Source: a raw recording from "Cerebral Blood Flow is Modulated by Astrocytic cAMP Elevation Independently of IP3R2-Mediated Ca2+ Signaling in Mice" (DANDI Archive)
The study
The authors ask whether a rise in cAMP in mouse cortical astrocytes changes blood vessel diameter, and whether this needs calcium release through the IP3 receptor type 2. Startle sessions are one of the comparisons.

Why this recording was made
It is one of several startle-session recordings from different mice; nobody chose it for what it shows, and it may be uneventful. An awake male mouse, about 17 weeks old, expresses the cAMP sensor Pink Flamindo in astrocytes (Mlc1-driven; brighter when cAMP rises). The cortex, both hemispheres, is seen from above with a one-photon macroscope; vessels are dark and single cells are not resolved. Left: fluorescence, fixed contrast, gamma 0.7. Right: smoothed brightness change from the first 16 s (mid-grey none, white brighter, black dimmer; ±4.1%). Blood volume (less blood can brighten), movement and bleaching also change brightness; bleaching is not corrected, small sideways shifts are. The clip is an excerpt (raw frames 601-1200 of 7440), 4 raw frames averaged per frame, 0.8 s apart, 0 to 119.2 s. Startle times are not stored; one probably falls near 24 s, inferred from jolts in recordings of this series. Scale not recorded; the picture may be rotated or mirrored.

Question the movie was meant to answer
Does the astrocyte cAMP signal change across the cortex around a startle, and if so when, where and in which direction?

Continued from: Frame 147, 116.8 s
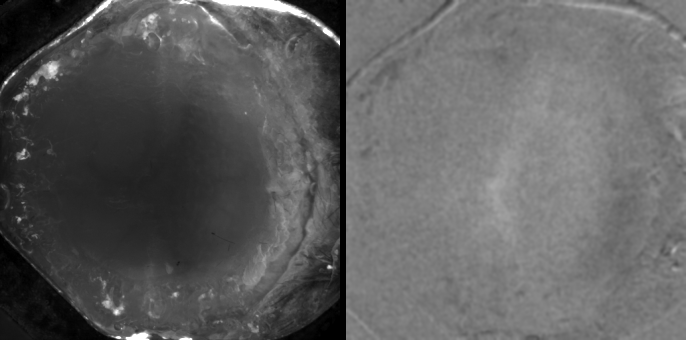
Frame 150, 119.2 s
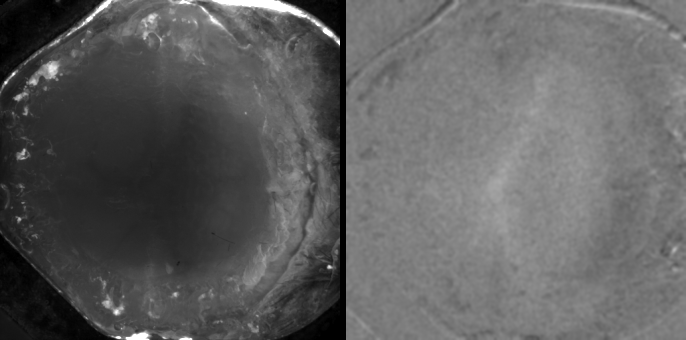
The brain ends the clip close to baseline, with no new event over these last 2.4 s and the venous sinuses still faintly brighter about 96 s after the jolt. The junction stays about 1% above baseline, while the upper transverse arm becomes a little easier to trace and the lower arm a little harder. These changes are about as large as the flicker between frames, so the partial re-emptying has neither clearly continued nor reversed.

The tissue beyond the sinuses remains only marginally lighter, both hemispheres are at baseline, and the outer rim is slightly darker, as before.

For the question asked, the early, Y-shaped brightening follows the great venous sinuses and is best explained by blood volume or mechanics. The slower lightening, which built from about 28 s and peaked by about 39 s, is the only candidate for an astrocyte cAMP rise. It was strongest beyond the transverse sinuses, probably over midbrain roof and cerebellum, and only about 0.4 to 0.5% in the two hemispheres, which responded alike. Without an independent measure of blood volume, none of it can be assigned to cAMP.

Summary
Astrocytes sit between synapses and vessels. In other work, startle releases noradrenaline, which can raise astrocyte cAMP through beta receptors over tens of seconds and also changes vessel tone, although startling air puffs raised calcium without detectable cAMP (PMC6981284). Here the brain stayed near baseline until 22.4 s, with small fluctuations along the venous sinuses. At 23.2 s, with a slight jolt at the rim, a Y-shaped figure brightened within 0.8 s. Its stem lies between the hemispheres and its arms match the transverse sinuses. It spread into a patch beyond +4.1% at 24.0–24.8 s, while both hemispheres rose by 1.4–2%, and it mostly collapsed by 26.4 s, when the hemispheres dipped 0.4–0.8% below baseline. Blood squeezed out and then returning, or tissue movement, probably explains this.

From 27.2 s the sinuses brightened again without a new rim jolt, peaked near 32–33.6 s and faded slowly, which suggests lasting loss of blood, though a depth change is possible. Tissue beyond the transverse sinuses lightened from about 28 s to 1.2–1.5% by 33–39 s, formed an arc from about 43 s and faded over the next minute. The hemispheres rose by only 0.4–0.5% and returned to baseline by about 87 s. The sinuses almost reached baseline at 108.8–112 s, partly returned by 116.8 s and were still faint at 119.2 s.

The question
The movie answers this only partly. The sensor's signal clearly changes around the probable startle: brightening starts at 23.2 s, is strongest along the venous sinuses and beside their junction (24.0–24.8 s), and returns there from about 27 s (29.6 s). That brightening is too fast and vessel-shaped to be read as astrocyte cAMP.

The candidate for a cAMP rise is the slow lightening from about 28 s (36.8, 52.0 and 63.2 s). Its direction is upward. Both hemispheres show it equally but weakly, near 0.4–0.5% at 36.8 s; it is about three times stronger beyond the transverse sinuses, probably over midbrain roof and cerebellum rather than cortex. It grows in step with the sinuses and partly fluctuates with them, so less blood could produce all of it. A cortical cAMP rise is therefore not shown. The inferred startle time and single event limit this further.

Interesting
1. The sinuses respond twice: within 0.8 s of the jolt, then over several seconds without stronger rim movement, with a general dimming between. Four other mice of this series show a similar Y at their jolts and again by about 29–31 s. Pressure could empty the sinuses first, and venous narrowing to make room for tissue blood could follow, as proposed for running mice (PMC11931294). I am fairly sure of the two phases and the vessels, but unsure of the cause. Labelled plasma imaged in depth, with intracranial pressure recording, would test this.

2. The slow lightening is strongest beyond the transverse sinuses, and from about 43 s forms an arc around a dimmer centre. The four other mice also stay lighter there than in the hemispheres about 25–35 s after the jolt. Glia there may respond more or carry more sensor, or blood volume may differ. I am fairly sure of the pattern, moderately sure of the anatomy and unsure of its origin. Blood-volume imaging, a cAMP-insensitive sensor and beta-receptor block would help; block alone could also alter vessels.

3. The sinuses fade by 108.8–112 s and partly return by 116.8 s, without a rim jolt, and the surrounding tissue follows. Similar small swings along the sinuses occur before the startle. Blood volume may fluctuate with arousal. I have low confidence in the cause, because the change is small. Longer recordings with pupil, whisking and breathing measurements would test this.

